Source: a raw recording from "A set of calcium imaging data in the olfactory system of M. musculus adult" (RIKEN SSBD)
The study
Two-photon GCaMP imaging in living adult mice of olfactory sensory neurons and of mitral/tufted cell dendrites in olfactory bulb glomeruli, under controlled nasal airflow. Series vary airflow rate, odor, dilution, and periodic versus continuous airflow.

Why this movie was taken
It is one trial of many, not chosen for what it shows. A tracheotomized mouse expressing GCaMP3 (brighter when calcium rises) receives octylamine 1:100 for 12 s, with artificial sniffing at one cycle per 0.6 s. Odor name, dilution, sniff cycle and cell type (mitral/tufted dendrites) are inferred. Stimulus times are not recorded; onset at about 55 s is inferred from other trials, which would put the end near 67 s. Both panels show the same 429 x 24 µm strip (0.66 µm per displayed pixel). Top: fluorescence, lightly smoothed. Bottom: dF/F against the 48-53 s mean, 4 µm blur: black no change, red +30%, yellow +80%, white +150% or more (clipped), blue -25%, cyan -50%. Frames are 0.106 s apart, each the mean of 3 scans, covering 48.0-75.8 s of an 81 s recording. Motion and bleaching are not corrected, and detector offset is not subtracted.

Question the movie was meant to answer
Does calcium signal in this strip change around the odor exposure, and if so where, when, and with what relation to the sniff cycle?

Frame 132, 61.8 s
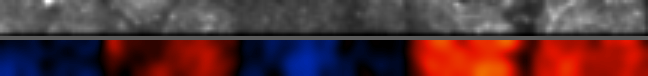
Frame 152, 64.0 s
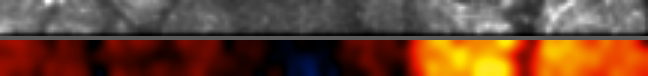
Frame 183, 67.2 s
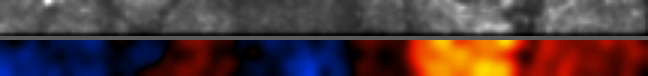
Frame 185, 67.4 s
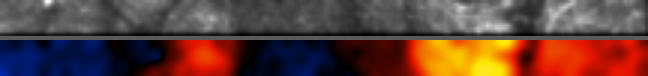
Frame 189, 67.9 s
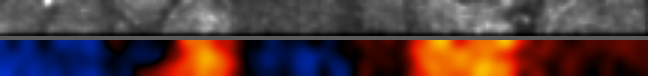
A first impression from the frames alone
One compartment pulses in antiphase to the sniff-locked responders after first pulsing in phase. Seen: before odor and on the first odor sniff, this neuropil crests with the far end. It flattens at about 59.6-61.4 s. From about 61.5 s it rises to 15-20% in the others' troughs and falls to 5-8% or lower at their crests (for example low at 67.0 s, high at 65.4 and 66.2 s). Established: glomeruli can differ in preferred sniff phase, and periglomerular or short-axon inhibition is sniff-timed. Inference: the same tissue flips phase within one exposure after a flat interval, so its phase is not a fixed property of its input. Sniff-timed inhibition may carve troughs into a growing tonic excitation, with the flat interval as the point where the two cancel. A gradually delayed sensory input would instead slide in phase without a flat interval.

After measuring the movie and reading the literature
A smell input unit reverses its sniff rhythm
In one patch of one mouse's olfactory bulb, in a single trial, calcium pulses that rose in step with other patches faded about five seconds into a smell, came back upside-down relative to the sniff clock, and stayed so for about eight seconds after the smell's inferred end; the cause is untested.

First, what could not be done: there is one trial, no other movie, and no way to block inhibition or separate cell types. Cause and repeatability are untested.

The strip crosses several glomeruli filled with mitral/tufted dendrites (cell type inferred in the record). Even without odor they pulse at the 0.6 s sniff rhythm, most near one phase and the middle one about 65-73 degrees away. The compartment beside the wedge is in phase with the far end in 19 of 19 cycles before 59.5 s, including the first odor sniffs. Its pulses shrink, nearly vanish at 60.3 s (0.013 +/- 0.009), and return inverted: after 61.3 s they are more than 90 degrees from the far end in 24 of 24 cycles. The other regions keep their phase during the odor, so the clock did not move. The inverted rhythm fills the compartment and stops at its borders, and lateral motion is far too small to explain it. Averaging three scans per frame affects all regions alike. The observation stands.

The interpretation stands only in part. One component shrinking through zero and regrowing fits better than a constant-size slide or an abrupt flip, and slow slides of 2.4 s or more are excluded. Against it, a slide completed within 0.6 s produces the same dip in 54% of simulations, the phase drifts through the minimum, and a free fit is better in three of four comparisons. Cancellation is favored, not proven. Borrowed light from neighbours could also have supplied the early rhythm, but that rhythm peaks inside the compartment itself.

Tonic excitation was not growing. The mean fell as the inverted rhythm grew, and after the inferred odor end it rose to 0.59 and decayed to 0.07 while the rhythm stayed inverted in 14 of 14 cycles. The reversal therefore outlasts the odor response, at least to 75.8 s where the excerpt ends. The neighbour of the outermost compartment also leaves the shared phase after odor, in 9 of 14 cycles at low amplitude.

Sniff-timed inhibition fits the deepening troughs and the rise at odor end. Late excitatory input that facilitates across sniffs and two sets of dendrites with different timing fit too.

The nearest paper opened, PMC7378796, reports an odor-evoked phase advance of about 60 ms in putative mitral cells. A midway reversal and its persistence were not in the papers read. The likely source paper, on phase coding, could not be opened and may contain it. Repeats, blank air and other sniff periods would decide.

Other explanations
1. Two sets of dendrites in one glomerulus (for example tufted and mitral), one fading, one growing, no cell changing phase. FOR: the two types differ in sniff timing (150 vs 269 ms after inhalation at baseline). AGAINST: nothing here separates cells. About 30%; a form of the two-component account.
2. Excitatory input facilitates late in the cycle, without inhibition. FOR: glutamate input facilitates, adapts or is suppressed over inhalations and M/T calcium follows it. AGAINST: reported latencies spread over 127-187 ms, less than the half cycle (300 ms) needed. About 25%.
3. A delay sliding at constant size. FOR: the phase does move in the delaying direction; a slide within 0.6-1.2 s reproduces the dip. AGAINST: slides of 2.4 s or more excluded (0 of 400); worse fits. About 20%.
4. Light from neighbours supplies the early rhythm, so only the late one is the compartment's own. FOR: subtracting 0.4 of L abolishes the baseline rhythm and the reversal with it. AGAINST: the early rhythm peaks inside the compartment (raw ratio to L 0.46-0.54 at x 190-220, 0.28-0.31 at both edges) and M, next door, lies about 65-73 deg from L. About 10%. Growth of antiphase would remain.
5. Depth motion, drift or display. AGAINST: sharp border, unchanged neighbours, shifts of hundredths of a pixel. About 4%.
Percentages overlap: 1, 2 and inhibition are mechanisms within the two-component account.

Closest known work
Nearest opened: PMC7378796. Same: odor changes the sniff phase of putative mitral cells (269 to 207 ms after inhalation, anesthetized), tufted timing is fixed. Differs: an advance of about 60 ms, grouped by response size; no half-cycle reversal midway through an exposure.
PMC8059884 (opened passages). Same: glutamate input to M/T cells changes over successive inhalations within one exposure and calcium follows. Differs: changes of amplitude and latency; no reversal in the passages read.
What is left as new against these: one compartment's reversal through near-zero amplitude about 5 s into a steady exposure, and its persistence after odor.
Iwata et al. 2017 (no PMC id, not opened): same theme by title; delayed reversal unknown.
PMC3610170 (opened passages): sniff-locked M/T glomerular signals and habituation; no reversal in the passages read.
PMC6597857 (opened, one passage): feedforward inhibition may cause long-latency M/T responses to a single inhalation.
PMC4672005 (opened passages): M/T temporal profile changes with adaptation and dilution; spikes.
PMC3432043, PMC12236928: opened by keyword, nothing relevant found.
PMC5179112 (not opened; abstract): respiration-timed excitation then inhibition of M/T cells.

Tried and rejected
Color-panel artefact: rejected, the gray panel gives the effect. Lateral motion: rejected. Averaging: each frame is the mean of 3 scans, giving about 5.7 samples per 0.6 s cycle; this lowers amplitude equally everywhere and cannot invert one compartment. Pooling pixels that flip at different times could deepen the dip; most central blocks cross zero within 1-2 cycles of each other, edges later, so this is a minor contribution. The 3-cycle window makes even a 0.6 s slide look like cancellation (54%). Excerpting: the movie ends at 75.8 of 81 s, so recovery was not seen. A single focal plane could mix neighbouring processes (rival 4). Tonic level as driver: signed amplitude versus mean rho 0.83 at 56-61.5 s, -0.03 at 61.5-67 s, -0.80 after odor: no consistent relation. Antiphase growth goes with declining L, O and wedge signals (rho -0.77 to -0.86), but all are monotonic in time, so no cause can be drawn; A's oscillation does not covary (rho -0.05). Single-cycle fits are noisy near the minimum.

